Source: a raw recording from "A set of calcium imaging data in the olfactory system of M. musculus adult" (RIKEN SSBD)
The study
In vivo two-photon GCaMP imaging of the adult mouse olfactory system, from sensory neuron cell bodies and their axon terminals to mitral/tufted cells, comparing activity during nasal airflow and during odors at several dilutions.

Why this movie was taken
It is one trial of a series on mechanosensory (airflow) responses, not chosen for what it shows. It films olfactory sensory neuron cell bodies in the olfactory epithelium (site inferred from a folder name); the GCaMP variant is not recorded. Artificial sniffing, about one cycle per 0.6 s (inferred), is probably followed by an unidentified odor. Stimulus times were not recorded; odor onset near 49 s is inferred from signal timing in sampled trials of the series. Both panels show the same 509 x 24 µm strip (0.66 µm per pixel). Top: fluorescence in gray, lightly smoothed. Bottom: dF/F against the mean of 42-47 s, blurred: black no change, red +18%, yellow +48%, white +90% or more, blue -15%, cyan -30%. 282 frames, 0.106 s apart, each the mean of 3 scans, cover 30.0-59.8 s of a 60 s recording. There is no motion or bleaching correction; airflow may move the tissue.

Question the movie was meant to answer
Does fluorescence in these cell bodies change during artificial sniffing or the probable odor period, and if so, where and when?

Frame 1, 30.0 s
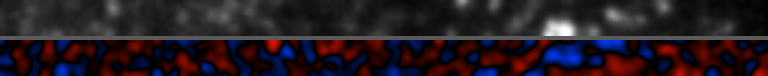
The strip holds olfactory sensory neurons, probably imaged at their cell bodies in the olfactory epithelium. Each mature neuron typically expresses one odorant receptor type, sends a dendrite with cilia into the nasal mucus and an axon to the olfactory bulb. From other work, receptor binding drives Golf and adenylyl cyclase III. The cAMP opens CNG channels, calcium enters and gates a depolarizing chloride current, and spiking brings further calcium into the soma, where GCaMP reports it. Some of these neurons also respond to airflow pressure, apparently through the same cAMP cascade. The experiment asks whether artificial sniffing alone raises calcium, and how a probable odor near 49 s adds to it.

At this moment the neurons show no coordinated response: small, weak rises and falls relative to the later 42-47 s reference are interspersed along the whole strip, as expected from noise and perhaps slight tissue shift. Resting fluorescence is uneven, with many dim cell-sized spots and one very bright cell or cluster, which may reflect higher GCaMP expression, higher resting calcium or better focus. The decrease along that bright cell's edge, with a rise nearby, could be displacement rather than lower calcium. One frame cannot reveal sniff-locked activity.

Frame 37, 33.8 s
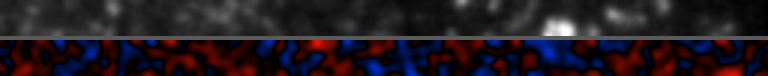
The neurons show no sustained response, but the strip is not idle: GCaMP signal in cells and dim tissue rises and falls together by about 2-3% once every 0.6 s, the inferred sniff period. The swing is uneven. Several bright cells, mostly near and beyond the brightest cell or cluster, vary by 5-10%, while others barely change. One bright cell beyond the cluster swings most, reaching 12-19% above reference near each peak and falling below it between them. It repeats every cycle, so it is not a spontaneous burst, although olfactory neurons do fire without odor at rates set by their receptors [PMC8531253].

Airflow pressing on the epithelium and shifting cells through focus could produce this, and so could a small pressure-evoked calcium signal in a subset of neurons.

The reduced signal along the upper edge of the brightest cluster averages about 5% below reference throughout, so a small lasting displacement relative to 42-47 s is likely, though lower calcium is possible.

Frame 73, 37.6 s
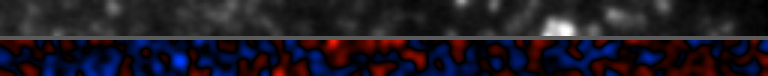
The olfactory sensory neurons remain without a sustained calcium response, while the 0.6 s swing continues unchanged across cell bodies and dim tissue. The mild decreases around 35.1-35.7 s are troughs of that cycle, and comparable troughs come and go throughout these seconds. The bright cell beyond the brightest cluster still swings most, peaking 12-20% above reference in nearly every cycle and returning to or below it between peaks. No cell body holds an increase the way a sustained receptor-driven response should.

The reduced signal along the brightest cluster's upper edge weakens from about 4% to 1-2% below reference. A slow drift of the tissue toward its position in the reference period fits this better than calcium recovering at one cell's rim.

This does not mean the neurons are silent: sparse spikes may be lost in the noise, and if sniffing also continues through the 42-47 s reference, any steady airflow-driven calcium would be subtracted. Only a change relative to that state would show.

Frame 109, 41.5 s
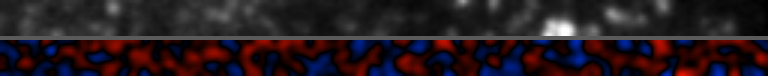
The olfactory sensory neurons show no sustained, cell-specific response; what moves is still the 0.6 s cycle shared by cell bodies and dim tissue. Its size, about 2% either side of the mean, and its timing are the same as at 30 s, so the airflow drive is steady and the neurons neither adapt to it nor build on it visibly. The low signal at 38.3 s and the high signal at 40.2-40.8 s are different phases of this cycle, not a slow swing.

One bright cell beyond the brightest cluster reaches 11-14% above reference at 40.2 and 40.8 s, but it did much the same at 38.5 and 39.0 s and falls below reference between peaks. It therefore follows the sniff cycle more strongly than its neighbours rather than firing a burst.

Tissue moving through the focal plane with each sniff explains this more easily than calcium entry. A pressure-sensitive subset of neurons remains possible, since artificial sniffing evokes signals in about half of glomeruli [PMC13116878].

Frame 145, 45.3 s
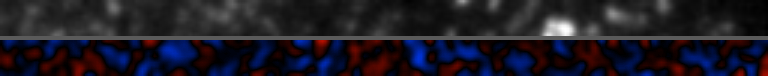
The neurons remain without a recognisable sustained calcium response, and no cell body holds an increase. From 42 s the strip is inside its own reference window, so values near zero are partly built in; this quiet shows only that no neuron departs strongly from its average, not that firing or steady airflow drive is absent.

The 0.6 s cycle persists at nearly its earlier size and unchanged timing. The bright cell beyond the brightest cluster stands near reference at 42.1 s, then again peaks 12-14% above it at 42.6 and 43.8 s. A swing that returns with each sniff favours movement, or a small signal evoked by each pressure change, over spontaneous bursts.

At 45.3 s GCaMP signal leans slightly below reference in many places because the cycle is falling toward a trough. The decrease ignores cell outlines, so a slight focus shift is likelier than neurons lowering their calcium together.

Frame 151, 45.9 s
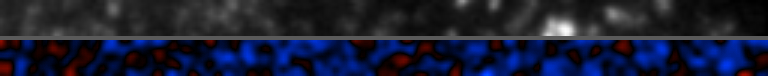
The olfactory sensory neurons still show no sustained calcium response of their own; instead, the whole strip brightens and dims together within a fraction of a second. The GCaMP signal leans low around 45.5 s, turns mostly positive at 45.6 s, is mixed again by 45.7-45.8 s, and is below reference almost everywhere at 45.9 s. Cell bodies and the dim tissue between them change alike, and the bright cells keep their positions and outlines.

This is one turn of the 0.6 s cycle that has run without a change in timing since 30 s, which ties it to the artificial sniff rather than to a heartbeat or random flicker. Somatic calcium is cleared, and GCaMP typically releases it, over hundreds of milliseconds or more, so a strip-wide reversal in about 0.1 s is unlikely to be mainly neural. A few edges between cells brighten while most of the strip dims, as expected if each sniff nudges tissue through focus. A small pressure-evoked signal in some cells could still lie beneath it.

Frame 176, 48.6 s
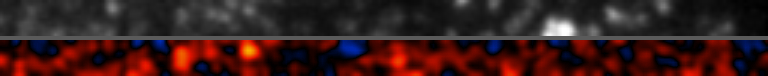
Several olfactory sensory neurons now appear to begin a calcium rise, the first change here that is both strong and cell-sized. Through 47.7 s the strip shows only its 0.6 s cycle and noise; at 48.1 s it leans weakly above reference. From about 48.5 s two cell-sized spots on the far side of the strip from the brightest cluster climb, reaching roughly 25-40% by 48.6 s, with weaker ones between them and that cluster. The two strongest also brighten in the raw fluorescence without obvious displacement.

Scattered cells rising unequally within about 0.2 s fit the start of an odor response, slightly before the estimated 49 s: neurons whose receptors bind the odorant would fire and load their somata with calcium. The rise coincides with the bright phase of the sniff cycle, as expected if one sniff carries the odor in. A change in airflow pressure could also recruit them.

The milder rise across most of the strip, including dim tissue, is that same bright phase, perhaps with some out-of-focus neuronal signal. Persistence in the same cells would confirm a response.

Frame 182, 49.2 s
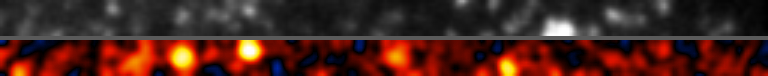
A scattered subset of olfactory sensory neurons is now loading with calcium, and persistence in the same cells makes a real response much more likely than flicker. The strongest climbs in steps about one sniff apart: it jumps near 48.6 s, creeps up, then jumps again at 49.2 s to roughly 80-90% above reference, while its strong neighbour reaches 65-75%. The isolated third cell reaches about 30-40%. A fourth, close to the brightest cluster, climbs fastest after 48.8 s and reaches roughly 50%. Weaker rises appear beside the strong pair and at the strip's far end.

The steps suggest that each artificial sniff delivers a fresh dose of odorant and the soma adds calcium faster than it clears it. Tissue movement at the same rhythm exaggerates them, but movement alone would not leave the signal higher after each one.

Many neighbours, including most of the brightest cluster, stay near reference apart from the sniff cycle, so resting brightness does not predict response. Such selectivity fits odor binding to particular receptors, with affinity or odorant access probably setting size and delay. Recruitment of pressure-sensitive neurons by changed airflow remains possible.

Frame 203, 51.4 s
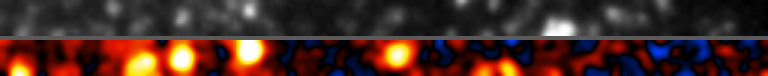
A fixed subset of olfactory sensory neurons is now holding or still building high calcium, which confirms the response I suspected: it has lasted over two seconds in the same cell bodies. The strongest neuron passes the 90% display ceiling, but its raw fluorescence shows it still climbing in sniff-paced steps to roughly 175-180% above reference by about 51.3 s; its strong neighbour reaches about 110-140%. Others load more slowly: the third climbs from 30-40% to roughly 75-85%, and the weak rises beside the strong pair and at the strip's end become clear responders. The neuron near the brightest cluster instead levels off near 50% by about 50 s and begins to slip, while a cell beside it emerges gradually.

These different time courses probably reflect receptor affinity, odorant arrival through mucus and each cell's balance of calcium entry and clearance. Repeated odor delivery or slow clearance could sustain the signal. Most of the brightest cluster changes by only a few percent, but a small patch at its edge rises 15-20% with the responders. Neurons beyond it show only the sniff cycle, arguing against a uniform airflow effect, though selective pressure-sensitive recruitment remains possible.

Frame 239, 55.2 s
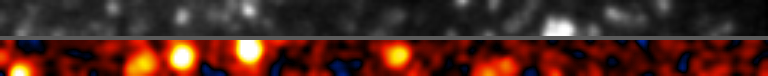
Most responding neurons now pass their peak and begin to lose calcium, at different rates, and no clear new responder joins. Both strong cells still fill the 90% display ceiling, but the ceiling hides a change: judged from raw fluorescence, the strongest falls from about 175% to 140% above reference, and its neighbour from about 140% near 52.5 s to 110%. The isolated third neuron falls faster, from 75-85% to about 50%, the dimmer one beside the strong pair sinks from about 60% to 45%, and the neuron near the brightest cluster halves to about 25%. The neuron at the strip's far end is the exception, holding near 70%.

Clearance now exceeds entry in most cells, probably through adaptation or a fading odor. Calcium-calmodulin desensitisation of CNG channels is one candidate, but mice lacking it adapt nearly normally and instead end their responses late [PMC8531253], so other feedback is probably involved. Without stimulus timing, these cannot be separated. The brief lifts above reference beyond the brightest cluster are bright phases of the 0.6 s sniff cycle, not recruitment.

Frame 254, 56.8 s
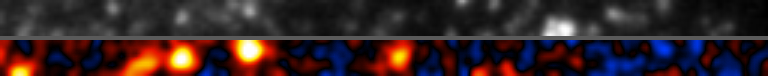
The responding neurons are slowly losing calcium, although none has returned to rest. The two near the brightest cluster sink from about 25-30% to roughly 20-25%, and the neuron at the strip's far end drops out of the display ceiling. In the strongest pair the saturated cores shrink by 56.8 s, and raw fluorescence confirms a real decline beneath the ceiling: the strongest falls from about 140% to 115-120% above reference, and its neighbour from about 110% to 100%. The isolated third neuron falls to about 40%. Clearance by pumps and exchangers probably now outpaces entry, whether from adaptation or fading odor.

The whole strip, including dim tissue and non-responders, dips at about 55.5, 56.2 and 56.8 s and recovers between, so part of the final dimming is this shared swing. It continues, with unchanged timing, the 0.6 s cycle seen since 30 s, before any odor. In the two strongest cells the swing grows as they brighten, which fits focus movement acting on whatever fluorescence is present, though odor arriving with each sniff or a small pressure-evoked signal could add to it.

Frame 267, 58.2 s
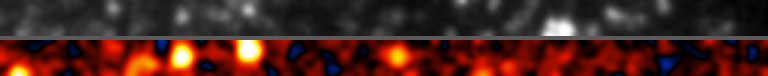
The responding neurons still hold raised calcium about nine seconds after it began to climb, but the decline continues. The strongest cell stays at the 90% display ceiling only because it remains above it: its raw fluorescence slips from about 117% to 110% above reference, and its neighbour from about 100% to 90%. The neighbour's saturated core broadens at 57.0-57.6 s and narrows again, following the sniff cycle on top of that slow loss. The far-end neuron declines from about 60% to 55%. The weaker cells change little here: the isolated third around 35-45%, the dimmer one beside the strong pair around 35%, and the two near the brightest cluster around 15-25%. Continuing drive with slight adaptation, or very slow clearance, could produce so gradual a fall.

Non-responders and dim tissue dip at about 57.5 and 58.0 s and rebound within 0.1-0.2 s each time, too fast for somatic calcium clearance and on schedule for the 0.6 s cycle.

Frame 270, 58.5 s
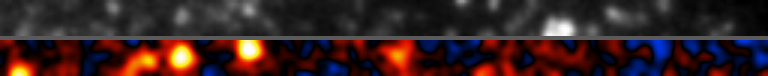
The responding neurons keep their calcium raised, and no loss within these 0.3 s stands apart from the shared sniff cycle. The strongest cell remains near or above the 90% ceiling, and its strong neighbour stays close to it with a slightly smaller saturated core. The isolated third neuron slips from about 45% to 35-40%, while the dimmer cell beside the strong pair rises briefly at 58.3 s and falls back. At the same time, non-responders and dim tissue go from mostly above reference at 58.2 s to patchily below it by 58.4 s. Calcium pumps and exchangers would hardly clear many somata that fast, so this is not a common end to the response.

By 58.5 s the dip is deepest around and beyond the brightest cluster. That unevenness fits slight tissue tilt or shift better than a uniform excitation change, though photon noise in dim tissue could contribute. The signal is entering the next trough, about one sniff after the 58.0 s dip, so the 0.6 s rhythm holds.

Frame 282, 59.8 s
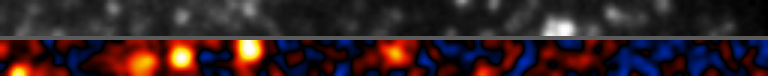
The responding neurons end the recording with calcium still raised, about 11 seconds after the rise began, though all seven clear responders are below their peaks. From raw fluorescence, the strongest ends near 100% above reference, down from about 175%, and its neighbour near 85-90%, down from about 140%; the display ceiling hid most of this. The far-end neuron has slipped to about 45%. The isolated third and the dimmer cell beside the pair lie around 30%, and the two near the brightest cluster around 10-20%. A fall spread over seconds is far slower than GCaMP itself typically responds, so continued but weakening drive or slow clearance remain possible; no full recovery was filmed.

Around them the strip dips at 58.5, 59.2 and 59.8 s and recovers between, most strongly beyond the brightest cluster. This is the same 0.6 s cycle that has run steadily since 30 s, so it follows the artificial sniff. Airflow nudging tissue through focus is its probable cause, though a small pressure-evoked signal cannot be excluded.

Overall, a selective subset responds from about 48.5 s, as expected for odor; no sustained airflow-evoked calcium response appears before it.

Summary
Olfactory sensory neurons turn receptor binding into cAMP, CNG-channel opening and spikes, and the resulting somatic calcium brightens GCaMP (known from other work). From 30 to about 48 s, the neurons showed no sustained response; instead cells and dim tissue swung together by about 2-3% every 0.6 s, the inferred sniff period, and some bright cells by 5-10%. From about 48.5 s, a scattered subset began loading with calcium, the strongest in steps about one sniff apart. By 49.2 s two cells had reached roughly 65-90% above reference, while most of the brightest cluster and many neighbours stayed near it. Raw fluorescence, which is not clipped at 90%, puts the strongest cell's peak near 175% at 51-52 s and its neighbour's near 140%. Most responders then declined: the strongest to about 100%, its neighbour to 85-90%, the isolated third neuron from 75-85% to about 30%. Only the far-end cell held until about 56 s. Calcium was still raised at 59.8 s, so recovery was not filmed. Such selectivity fits odor binding to particular receptors; the decline probably reflects adaptation, fading odor or clearance overtaking entry.

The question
Largely answered for the odor period. Fluorescence clearly rises in seven cell-sized spots: five on the far side of the strip from the brightest cluster and two near it, with weaker rises of 10-20% elsewhere, including a patch at the cluster's edge. The rise starts at about 48.5 s, is unmistakable at 49.2 s, and persists in the same cells at 56.8 and 59.8 s. Two sister trials of the same field show the same cells responding with nearly the same timing. During probable sniffing alone, fluorescence does change in step with a 0.6 s cycle from 30 s onward, without a sustained rise. Most of that is probably tissue movement; a small pressure-evoked signal is not excluded, and steady drive would be subtracted because the reference lies within the probable sniffing period. Without stimulus records, odor remains the likely cause of the later rise, not a proven one.

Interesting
1. Most of the brightest cluster barely responds, changing by a few percent, while cells dim at rest do. It may lack a matching receptor, or have high resting calcium or GCaMP near saturation, which would shrink dF/F. The weak response is fairly certain; the reason is not. Test with an odor panel and forskolin.

2. Responders lose signal at different rates: by the end the strongest pair and the far-end cell keep about 60-65% of their peak, the isolated third about 40%, and one cell near the cluster about a quarter. This could reflect receptor affinity, different adaptation, or GCaMP saturation slowing apparent decline in strong cells. The ranking is moderately certain, because similar fractions recur in two sister trials. Test with several dilutions, timed odor pulses and longer recordings.

3. The 0.6 s cycle keeps constant timing for 30 s and the same timing in two sister trials, so locking to the artificial sniff is very likely. Movement is favoured because the swing in the two strongest cells grows with their brightness and reverses sign at some cell edges; but it varies greatly between cells, as a pressure-sensitive subset would too. Test by stopping or changing the airflow, imaging a calcium-insensitive red marker, and comparing with CNGA2-deficient neurons.

